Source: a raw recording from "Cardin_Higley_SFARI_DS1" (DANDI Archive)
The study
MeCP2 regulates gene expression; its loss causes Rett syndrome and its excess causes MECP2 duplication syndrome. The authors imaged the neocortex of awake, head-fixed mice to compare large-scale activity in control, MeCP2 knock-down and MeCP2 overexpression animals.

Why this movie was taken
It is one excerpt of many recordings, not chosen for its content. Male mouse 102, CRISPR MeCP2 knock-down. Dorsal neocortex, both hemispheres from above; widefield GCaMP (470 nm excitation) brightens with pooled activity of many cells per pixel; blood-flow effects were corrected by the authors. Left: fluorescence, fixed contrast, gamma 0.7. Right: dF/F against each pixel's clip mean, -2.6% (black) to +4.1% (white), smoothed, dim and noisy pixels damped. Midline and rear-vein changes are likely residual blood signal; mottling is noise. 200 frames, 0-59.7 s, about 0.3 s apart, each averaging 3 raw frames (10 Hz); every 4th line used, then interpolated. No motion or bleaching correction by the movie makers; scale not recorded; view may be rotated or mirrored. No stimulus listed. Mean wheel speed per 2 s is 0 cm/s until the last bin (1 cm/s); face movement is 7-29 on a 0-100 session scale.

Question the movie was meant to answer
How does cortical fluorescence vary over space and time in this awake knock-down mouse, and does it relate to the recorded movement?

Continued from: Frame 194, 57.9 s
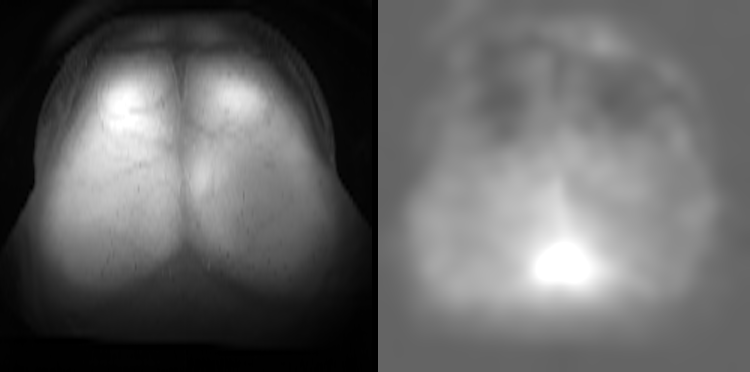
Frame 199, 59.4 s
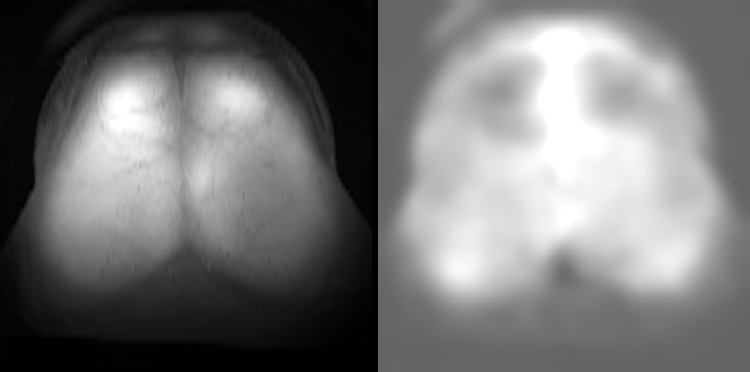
The cortex keeps its posterior surge going and builds it into the largest widespread rise of the movie. Medial parietal and retrosplenial cortex eases only slightly by 58.5 s, to 1.5-2%, and climbs again from 58.8 s. Most cortex then jumps by more than 1% in one 0.3 s step, to 3-4% above its mean by 59.4 s, strongest in medial parietal and posterior-lateral, probably visual, areas. Mirrored frontal patches, possibly secondary motor cortex, stay below their mean until 58.5 s and reach only 1.5-1.9%.

The wheel's first motion falls in this 2 s bin, which also has the joint-highest face movement of the clip (29). In other mice, facial movement and locomotion activate cholinergic and noradrenergic axons across dorsal cortex (PMC10238096), and arousal depolarises visual cortex but not every sensory area (PMC5883328), so an arousal-linked surge is plausible. The bin cannot show whether movement or cortex came first, and the posterior rise had already begun before it.

The probable venous confluence is beyond the display range at 58.8 s but falls to near its mean as cortex peaks, so its signal does not drive the jump. The frontal midline and rim brighten from 58.8 s and the midline then saturates, so sinus blood probably inflates the medial part. In other mice, even activity-independent GFP brightens by about 1% in visual cortex at locomotion onset (PMC12119086), so imperfectly corrected blood absorption could add to the rest.

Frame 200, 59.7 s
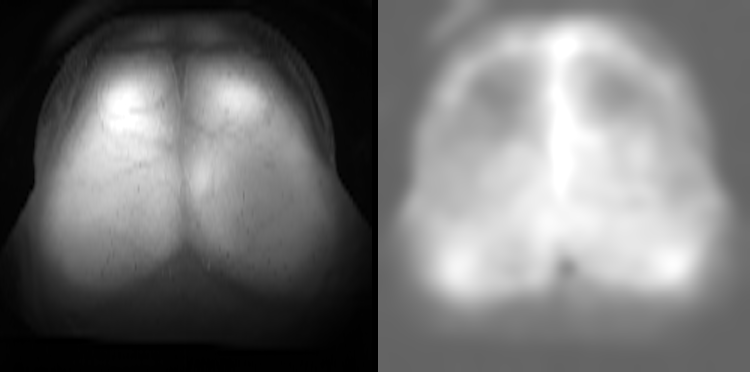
The cortex holds most of its widespread rise as the movie ends, but the balance shifts rearward. Frontal and anterolateral cortex slips back, slightly more in one hemisphere, while mirrored posterior-lateral areas, probably visual, stay far above their mean and medial-posterior cortex, probably retrosplenial, stays high or climbs slightly. Continuing arousal-linked or thalamic drive to posterior networks could explain this, with the paired frontal patches again recruited least. GCaMP's slow decay could also prolong the signal, and the clip ends too soon to distinguish a lasting active state from another brief surge.

The saturated midline narrows while posterior cortex stays high, so sinus blood probably inflates the medial part more than the posterior-lateral part. The probable venous confluence rises slightly, again without matching the cortex.

Over the minute, large bilateral and front-to-rear swings occur with the wheel still. The final rise may accompany movement onset, but one coarse wheel bin cannot establish that. In a control mouse of the same dataset, a bin with equally slight wheel motion holds a very similar rise, with bright posterior-lateral cortex and frontal midline around a dark confluence, so nothing here can be assigned to MeCP2 knock-down.

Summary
The dorsal cortex of this awake mouse fluctuates through synchronised firing in recurrent, callosal and thalamic circuits, probably scaled by arousal-linked neuromodulators; GCaMP reports the pooled calcium. With the wheel still for nearly the whole minute, matching areas of the two hemispheres move closely together (correlation above 0.9). Bilateral lows occur at 0.0, 4.8, 8.1-8.7 and 18.6 s, and several reverse within a second. Mirrored anterolateral frontal patches, probably motor cortex, fire brief events throughout: the largest at 14.7, 31.2 and 45.6 s, weaker ones at 7.8, 22.2, 24.3, 40.5, 41.7 and 53.4 s. Most rise within 0.3-0.6 s and are largely over within another 0.6 s. Posterior cortex surges at 26.1, 39.0, 54.6 and 57.9 s, while frontal cortex rises little or not at all. The largest widespread rise, at 59.4-59.7 s, builds on the last posterior surge, in the bin where the wheel first moves. Signals along the sinuses and frontal rim show that blood inflates some events, especially near the midline; the brain does not shift measurably in the plane of view.

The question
The movie answers the spatial and temporal part partly, and the movement part barely. Cortical activity is mostly bilateral, changes within 0.3-1 s, and alternates between frontal (14.7, 31.2, 45.6 s) and posterior (26.1, 39.0, 57.9 s) patterns over shared lows (0.0, 18.6 s). The venous confluence tracks posterior cortex (correlation about 0.7) more than frontal cortex (about 0.35), so true posterior amplitudes are the less certain.

Large swings without wheel motion show that locomotion is not required. The final rise coincides with the only wheel bin above zero, but one event in a 2 s bin cannot show order or cause. Face movement was low throughout (7-29). Its 2 s means do not follow frontal activity in the same bin (correlation about 0), and the 31.2 s burst falls in the bin with least face movement. They relate weakly to posterior activity (about 0.5, falling to 0.3 without the last 4 s), and brief actions could be missed. One control clip from the dataset shows swings at least as large and a near-identical rise in a bin with slight wheel motion, so MeCP2's effect cannot be judged here.

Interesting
1. Paired frontal areas are recruited least in the widespread and posterior rises (26.1, 39.0, 57.9, 59.4 s), at a quarter to a half of medial parietal cortex or less, yet they fire strongly alone. Frontal circuits may be inhibited or lack the shared input. I am moderately confident in the pattern, less in its cause: these areas overlap the brightest baseline fluorescence, which would shrink any added non-neuronal signal in dF/F. Isosbestic-corrected imaging and frontal electrode recordings would test this.

2. Frontal bursts recur every few seconds without wheel motion or raised mean face movement. Spontaneous thalamocortical or callosal synchrony could produce them, or small licks and twitches hidden by 2 s averaging. Lateral or anterolateral cortex falls below its mean after some of them (16.2, 32.1, 42.6, 48.0 s), but no more often than at random moments here, so recruited inhibition is not shown. Confidence is high for the bursts, low for their cause. Frame-rate face and tongue video, longer recordings and interneuron imaging would separate these.

3. Lateral patches, possibly whisker somatosensory cortex, resist some lows (0.0, 18.6 s) but fall selectively at other times (27.0, 46.2 s; strongly, in probably overlapping cortex, at 32.1 s). Sensory input may shift them independently of global state. Confidence is moderate for regional independence, low for whisking. Whisker mapping, atlas alignment and high-speed whisker video would test it.

